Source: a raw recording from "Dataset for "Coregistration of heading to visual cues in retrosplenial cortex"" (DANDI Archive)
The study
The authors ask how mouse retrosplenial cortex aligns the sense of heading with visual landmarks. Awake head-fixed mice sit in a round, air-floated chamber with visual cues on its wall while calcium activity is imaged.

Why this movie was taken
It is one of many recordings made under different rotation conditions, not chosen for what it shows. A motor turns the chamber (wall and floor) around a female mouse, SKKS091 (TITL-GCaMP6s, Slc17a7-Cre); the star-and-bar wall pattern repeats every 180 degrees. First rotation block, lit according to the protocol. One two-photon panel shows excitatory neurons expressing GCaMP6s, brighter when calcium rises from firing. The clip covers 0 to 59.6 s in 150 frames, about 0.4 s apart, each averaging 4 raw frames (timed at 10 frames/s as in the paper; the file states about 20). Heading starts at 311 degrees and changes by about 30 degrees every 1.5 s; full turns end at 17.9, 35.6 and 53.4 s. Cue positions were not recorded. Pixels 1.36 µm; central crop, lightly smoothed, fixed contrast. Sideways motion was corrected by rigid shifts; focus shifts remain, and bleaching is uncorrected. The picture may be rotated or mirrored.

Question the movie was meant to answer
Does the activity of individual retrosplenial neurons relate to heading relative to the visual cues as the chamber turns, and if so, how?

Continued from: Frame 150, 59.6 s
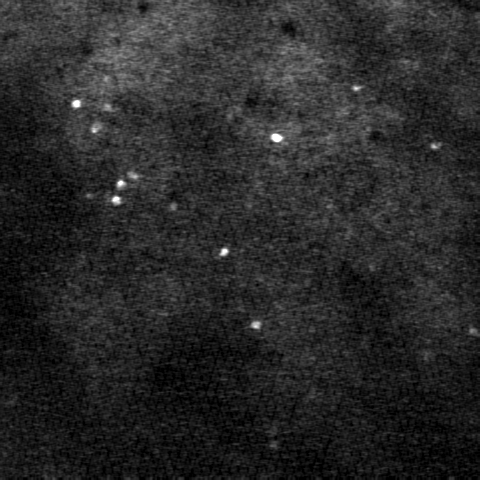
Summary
Retrosplenial excitatory neurons combine visual landmarks with heading and movement signals. Spikes let calcium in, GCaMP6s brightens, and it then dims over a second or more as calcium clears. Here a changing minority of neurons fired while most stayed dim. Two upper neurons held bouts from 8.0 to about 13 s; the lower of them is the crescent neuron, which saturated again from 26.8 to about 32 s and fired later near 37 to 40, 47 to 49 and 55 s. An elongated neuron and its probable dendrite rose from 16.4 s. The ring cell was active until about 10 s, silent from 12 to 36 s, then fired long bouts to the end. Opposite changes in neighbouring cells support real spiking. One clear depth shift came at 24.4 to 24.8 s. Within 0.8 s the neuropil haze rose about 40% and decayed over some 3 s, probably a field-wide activity wave. Shared rises at 7.6, 16.0, 21.6 and 37.2 s show no comparable change in tissue texture, so common input such as arousal explains them better than refocusing. The head stayed still while wall and floor turned, so stepping and touch, as well as vision, could have driven these cells.

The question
The movie answers it only partly, and weakly. Activity changes as the cues turn, but no cell shows reliable tuning. At 0 and 18.0 s the heading is nearly the same, yet the active sets differ: the trio's lower cells dim and the elongated neuron appears, although a central soma is bright in both. Heading alone therefore does not set activity. The best candidates for following the repeating landmark are the crescent neuron and the elongated soma beside it. The crescent's bouts fall near two opposite headings (about 110 to 250 and 340 to 40 degrees), and the soma beside it peaked at 30.0, 39.2 and 47.6 s, close to half a turn apart. Against this, the crescent was weak from 15 to 25 s, its neighbour missed 12, 21 and 56.5 s, and the ring cell fired an extra burst at 42 s. Across about 80 cells, activity fluctuated at the half-turn period nearly twice as strongly as at nearby periods, but chance alone could give this about 6% of the time, and the background varied similarly, so movement tied to the rotation is not excluded. Unrecorded cue positions and just over three turns prevent a firm conclusion.

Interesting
1. The ring cell, the crescent neuron and the elongated soma brightened together by 47.2 s, then quietened at different rates. They may share input but differ in spiking or calcium clearance. Sure of the co-activation, unsure of the cause. Test: activity correlations over many turns, forward, reversed and in darkness, with a calcium-independent label to track focus.

2. The tissue jolt at 24.8 s was followed within 0.4 s by brightening of the whole neuropil and about 40% of the cells. The mouse probably moved, and arousal may have spread through the network. Sure of the jolt and the brightening, unsure of the link; similar shared jumps also occur in another mouse after its chamber has stopped, so rotation is not required for them. Test: record pupil and limb movement alongside the same focus label.

3. The brightest cell stayed bright throughout but weakened by 36.0 s and resaturated by 37.2 s, with no matching change in tissue texture. It could be overfilled with sensor, unhealthy or firing tonically. Sure of its persistence, unsure of the reason. Test: a depth stack for nuclear filling, imaging at lower gain to avoid saturation, and a targeted electrical recording.

